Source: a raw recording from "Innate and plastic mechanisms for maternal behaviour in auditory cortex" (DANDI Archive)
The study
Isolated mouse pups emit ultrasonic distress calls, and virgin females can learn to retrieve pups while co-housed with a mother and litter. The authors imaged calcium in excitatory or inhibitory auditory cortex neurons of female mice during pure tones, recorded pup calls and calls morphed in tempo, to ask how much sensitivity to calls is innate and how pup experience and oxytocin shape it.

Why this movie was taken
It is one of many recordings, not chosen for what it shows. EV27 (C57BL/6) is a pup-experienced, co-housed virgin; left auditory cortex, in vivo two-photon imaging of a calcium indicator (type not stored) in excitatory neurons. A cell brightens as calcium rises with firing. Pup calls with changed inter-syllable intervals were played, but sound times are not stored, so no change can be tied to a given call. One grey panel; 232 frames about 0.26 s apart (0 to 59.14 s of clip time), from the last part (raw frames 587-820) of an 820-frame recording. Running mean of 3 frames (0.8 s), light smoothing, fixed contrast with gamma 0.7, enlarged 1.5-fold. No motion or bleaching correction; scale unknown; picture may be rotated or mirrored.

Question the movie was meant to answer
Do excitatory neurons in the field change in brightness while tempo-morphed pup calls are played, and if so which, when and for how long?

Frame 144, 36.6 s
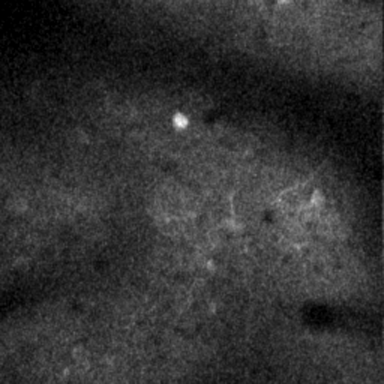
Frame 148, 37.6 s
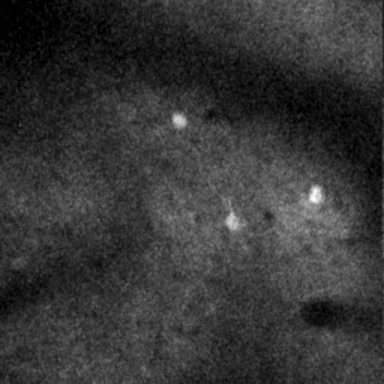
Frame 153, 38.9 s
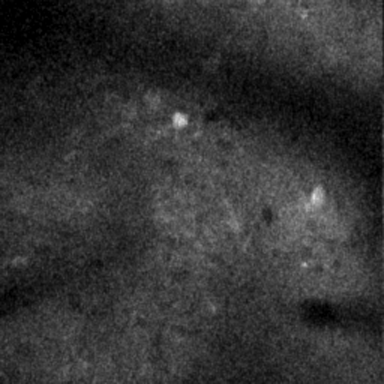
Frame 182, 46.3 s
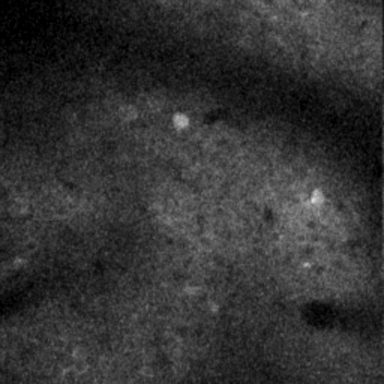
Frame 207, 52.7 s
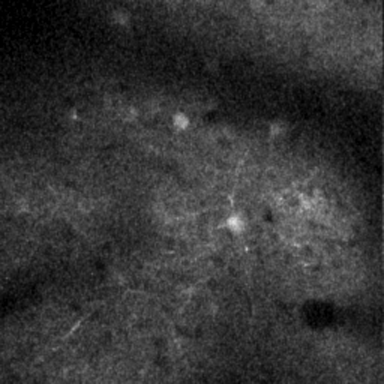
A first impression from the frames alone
The same set of cells and processes appears twice, in the same positions and a similar order, about 14 s apart. Seen: at 36.6-37.1 s and again at 50.7 s the mid-field soma with its long dendrite, an oblique process toward the vessel shadow, a horizontal process and two small spots occupy nearly the same places; at least the spots return at 52.7 s. The order also matches: dendrite visible, then compact soma with little dendrite (37.6 and about 51.7 s), then dendrite again (38.7 and 52.7 s). The notes treated the first episode as plane movement and the second mainly as firing, and did not compare the sets. Inference: either the tissue made the same depth excursion twice, which weakens the 50 s rise as firing, or a group of cells and dendrites was co-active twice and movement accompanied it. The soma stays bright to 59 s after most of the set is lost, so at least part of the second episode is probably calcium.

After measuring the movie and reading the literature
One neuron's branches flash together, again and again
Streaks and spots that flash in the same places around one auditory cortex cell are most likely that single neuron's own branches filling with calcium, because the same pattern lit up in 8 of 8 events across three recordings of one mouse, though the branches were not traced in depth and no sound times exist.

Two tests the full claim needs could not be run: no depth stack shows that each branch joins this soma, and no electrical recording or sound times show what drove it. One test went against part of the finding: the first flash (frames 144-146) adjoins real movement, with shifts at the 90th percentile and texture stability at the 12th, so taken alone it could not be called calcium.

The first reader's observation holds. A mid-field cell, its dendrite, two other processes and two spots appear near 37 s and return near 51 s in the same places within about a pixel. A mask drawn from the flash at frame 199 alone responds strongly at frames 145 and 208 and nowhere else in the clip. There are three flashes, not two.

The best reading is one neuron seen with its branches. The processes radiate from one soma, and in 8 of 8 events from three recordings of mouse EV27, seven of them independent of the mask, all 7 directions brighten together. No frame outside those events does this, and 0 of 3 movies of other mice show it, as expected where the cell is absent. Branches fade in about a second. The soma usually outlasts them: in E2b and in all five events of the other two recordings, but not in E1, where movement interferes.

The reader's movement reading fails for the later flashes. At frames 199 and 208 shifts are among the smallest in the clip and texture is as steady as usual, and 21 of 23 large-movement windows show no strong flash, the other two being the tail of E1. Small pure depth changes remain unmeasured. The order 'dendrite, compact soma, dendrite' comes from a jump exposing a different dendrite in the first episode, but from two bouts of activity in the second.

The group reading is not wholly excluded. A spot at (190,290) rises in some of the same events, the oblique process twice rises alone, and a distal process joins only at 208. Crossing neurites could supply a segment or two.

The running mean of three frames hides order below 0.8 s, but cannot make the same tree recur in separate recordings.

Soma and branches brightening together, with a slower soma, is known; the nearest paper opened is PMC6974354, with auditory cortex tufts in PMC9233502. Nothing new in kind is left. The source paper could not be opened. The use is a caution: near this cell, streaks and spots should not be counted as separate responsive neurons.

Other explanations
1. Repeated tissue movement into one depth. For: E1 adjoins a real jump, and its soma peak at 149 is contaminated. Against: E2a, E2b and frame 21 of rec_15980525 occur in the quietest 1-13% of windows; most large-movement windows show no flash (arbor z below 4 in 21 of 23; the exceptions, 146 and 147, are the tail of E1). Pure small z movement was not measured with a stack. 0.05 as main cause. 
2. Several neurons firing as a group. Against: radial layout about one soma, all 7 sectors in 8 of 8 events. For: some outside spots also rise in certain events; (190,290) had z=10.4 in E2a, 6.0 in E2b, 6.5 and 9.7 in one event of each other movie, but 1.9 in E1; the oblique process rises alone near frames 99 and 178. 0.07; a crossing neurite in one or two segments is quite possible. 
3. Averaging, scaling or splicing. The 3-frame running mean blurs time by 0.8 s and could exaggerate simultaneity and hide order below that, but cannot make a fixed tree recur 54 frames apart or in separate recordings. Fixed contrast and gamma saturate bright cells, not these thin branches. Under 0.01.

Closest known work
Nearest: PMC6974354 (opened, passages). Same: branches of one cortical neuron brighten together with the soma, about 3% branch-specific events, and slower somatic rise and decay. Differs: layer 5 apical dendrites, awake visual cortex, reconstructed cells. 
PMC9233502 (opened, passages): layer 2/3 dendrites in mouse auditory cortex, tuft branches of one neuron usually similar, occasional local events; differs in anaesthesia, fear learning, tuft focus. 
PMC6664352 (opened, passages): review; basal dendrites follow somatic firing well, and somatic calcium decays more slowly. 
Left as new: nothing in kind; only this example, in one cell of one mouse.

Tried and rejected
A hand-drawn apical path failed to show the dendrite in any event, although difference images show it; data-derived masks replaced it. Whole-field similarity to 144-146 drifted too slowly to be decisive. The texture test near the soma was redone in the far field. The automatic multi-spot search scored only 0.21 for this cell, so low values elsewhere mean nothing. Kinetics against the reading: in E1 soma and branches have equal half-decay (3 frames), confounded by movement; in rec_15980525 one event has zero lag; the soma in rec_15980527 rises only to z 2.6-3.7 by the same scale. The 23-frame decay and 8-frame lag listed for E2a are the climb into E2b and are not used; the first report wrongly counted that 23. Distal processes at (75,320) rose in E2b only (z 4.4, against 1.2 and 1.0), and were not added to the tree. The combined template of a check includes all three main events, so its main-movie response is circular; the other movies and the E2a mask are the independent tests.

